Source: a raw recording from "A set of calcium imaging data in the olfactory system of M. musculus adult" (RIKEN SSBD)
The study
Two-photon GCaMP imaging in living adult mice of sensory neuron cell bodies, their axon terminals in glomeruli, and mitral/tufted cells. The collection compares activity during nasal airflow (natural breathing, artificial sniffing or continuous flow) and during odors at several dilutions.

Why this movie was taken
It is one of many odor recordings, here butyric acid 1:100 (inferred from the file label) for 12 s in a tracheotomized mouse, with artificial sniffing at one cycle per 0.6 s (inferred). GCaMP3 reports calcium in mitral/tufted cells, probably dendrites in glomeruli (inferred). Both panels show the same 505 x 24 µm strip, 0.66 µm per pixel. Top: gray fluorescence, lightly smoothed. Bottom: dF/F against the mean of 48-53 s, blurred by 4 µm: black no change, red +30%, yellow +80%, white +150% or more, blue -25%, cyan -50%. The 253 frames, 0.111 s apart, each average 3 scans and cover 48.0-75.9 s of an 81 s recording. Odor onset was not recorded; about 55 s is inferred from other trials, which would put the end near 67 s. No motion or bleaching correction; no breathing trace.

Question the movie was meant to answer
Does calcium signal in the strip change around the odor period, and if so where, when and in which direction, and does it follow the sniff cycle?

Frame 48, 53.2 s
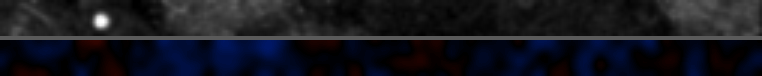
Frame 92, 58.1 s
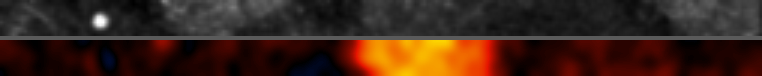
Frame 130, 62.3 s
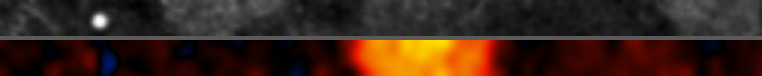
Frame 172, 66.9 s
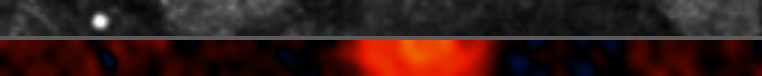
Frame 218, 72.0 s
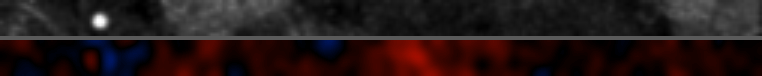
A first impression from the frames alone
Odor retimes one glomerulus within the sniff, and the delay outlasts the odor. The larger tuft trails the other airflow-paced glomerulus by about 0.05 s before odor, 0.15 s during it and 0.12 s more than eight seconds after offset (measured in earlier notes). At 67.0 s the responder is climbing while the larger tuft is still in its trough. Persistence into the odor-free period suggests lasting inhibition or altered sensory drive, not only a mix of odor and airflow inputs. The shift is close to one frame, so it rests on averaging over many cycles.

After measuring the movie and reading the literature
Sniff timing between glomeruli stays shifted after odor
In 4 of 4 trials in one field, butyric acid delayed one airflow-paced glomerulus by about 0.1 s within each sniff, and the timing gap to a neighboring glomerulus stayed about 0.075 s wider for the 9 s that could be watched after odor, probably because the neighbor moved earlier rather than because the delay lasted.

The tests that would settle this could not be run: there is no airflow trace, no blank trial and no second field or odor. What follows comes from four trials of one field.

In this mouse, artificial sniffing drives rhythmic calcium signals in several glomeruli even without odor. The question was whether butyric acid delays one of them within the sniff, and whether the delay outlasts the odor.

The measured lag is real in 4 of 4 trials. The larger tuft trails the paced glomerulus beside the responder by 39-49 ms before odor, 150-177 ms during it and 109-132 ms from 4 to 9 s after it. The excess after odor is 70-76 ms per trial; simulations with constant phase, real trends and three-scan averaging never gave more than 50 ms in 200 runs. Haze subtraction leaves it in place. It shows no consistent decay, falling in one trial and rising in another.

A lag between two glomeruli does not say which one moved. I estimated the sniff clock from the small paced motion of a bright spot and from pre-odor signals: 1.6649 Hz, or 1.6656 without the trial whose motion reference failed. With the first, the tuft is delayed by 81-110 ms during odor and is +3±13 ms from its start afterward, while the neighbor is 71±13 ms early; with the second the values are +12±14 and -62±14. Without the motion clock the answer softens to +30±16 and -44±16, and at 1.670 Hz nearly all the change would fall on the tuft. Post-odor signals themselves fit a rate of about 1.668-1.669 Hz, against my reading. I favor the neighbor's advance at about 70%.

The odor-period delay would fit a late odor-driven component added to the airflow rhythm; this is inferred. Odor-induced phase shifts of airflow-driven oscillations are, by a second-hand summary in PMC12506969, a result of Iwata et al. 2017, the probable source.

After offset the neighbor's oscillation falls to 33-52% of its starting size and recovers by 72-76 s, in 4 of 4 trials. Rebound from inhibition, receptor adaptation or lingering odor could each explain this; none was tested. Lingering odor is a serious rival, since the responder is still 50-64% above baseline at 75-76 s. Haze makes the neighbor's phase during odor uncertain.

I found no printed report of a changed airflow phase seconds after odor, but the likely source could not be opened. The first reader's numbers stand; its claim that the tuft's own delay persists is probably wrong.

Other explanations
1. Lasting delay of the larger tuft (the first reader's reading): about 20%. For: a clock near 1.670 Hz would put +68 ms on the tuft and -7 on the middle, and the responder's rate in odor is 1.670-1.672. Against: the joint clock, and tuft dF/F back at -0.04 to +0.07 after 72 s. Shared movement of both regions makes up most of the rest (about 10%).
2. Residual odor in nose or tubing as the cause of the post-odor shift: about 35%, compatible with a neighbor advance. For: responder still +50 to +64% at 75-76 s, 4 of 4; lag falls in FOV1_6. Against: no consistent decay in the other three. Slow calcium decay could also hold the responder up.
3. Haze from the responder: under 5% for the post-odor lag. During odor it is a real problem: middle and responder share phase within about 10 ms and the dark gap oscillates too, so the middle's own odor-period phase is uncertain.
4. Motion: under 5%. Spot position SD 0.12-0.53 display pixel, drift below 0.9.
5. Averaging, 8-bit display or trend fitting: under 5%. Simulated false shifts never exceeded 50 ms in 200 runs, and at most 0.01% of region pixels clip.
6. Drift unrelated to odor: about 5%. Phases step at onset and offset in 4 of 4 trials, but the no-odor test could not be run.

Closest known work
PMC12506969 (opened in part): nearest opened; its discussion reports that odor shifts the phase of airflow-driven mitral/tufted oscillations (Iwata et al. 2017). Same: odor-period shift. Differs: nothing on phase after offset in the parts read, and its own data are inhibitory neurons and behavior.
Iwata et al. 2017: not in the open collection, not opened; post-odor phase unknown.
PMC7378796 (opened): putative mitral cells advance on odor, tufted cells do not; measured only during odor.
PMC8059884 (opened, passages): some glutamate input outlasts odor; no phase after offset there.
PMC4585128 (opened, passages): 30 s odor lowers later glomerular responses for minutes, through the periphery; amplitude only.
PMC3610170 (opened, passages): glomerular mitral/tufted time courses and offset effects of sniffing; no post-odor phase shift found there.
PMC3761593 (odor afterimage, recalled): not in the collection, untested.
Left as possibly new: a changed airflow phase between glomeruli seconds after odor.

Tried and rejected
Haze subtraction did not remove the post-odor lag. Constant-phase simulation did not reproduce it. Motion was rejected as the source but used as a clock. The responder as clock was rejected: its rate in odor (1.670-1.672 Hz) differs from tuft and middle (1.6615-1.667), so at least one drifts. The far tuft was too weak and scattered as a reference. Motion phase failed in FOV1_6 after offset, moving both regions by about -110 ms. An earlier wording, that the middle oscillation nearly vanishes after offset, was too strong: it falls to 33-52%.

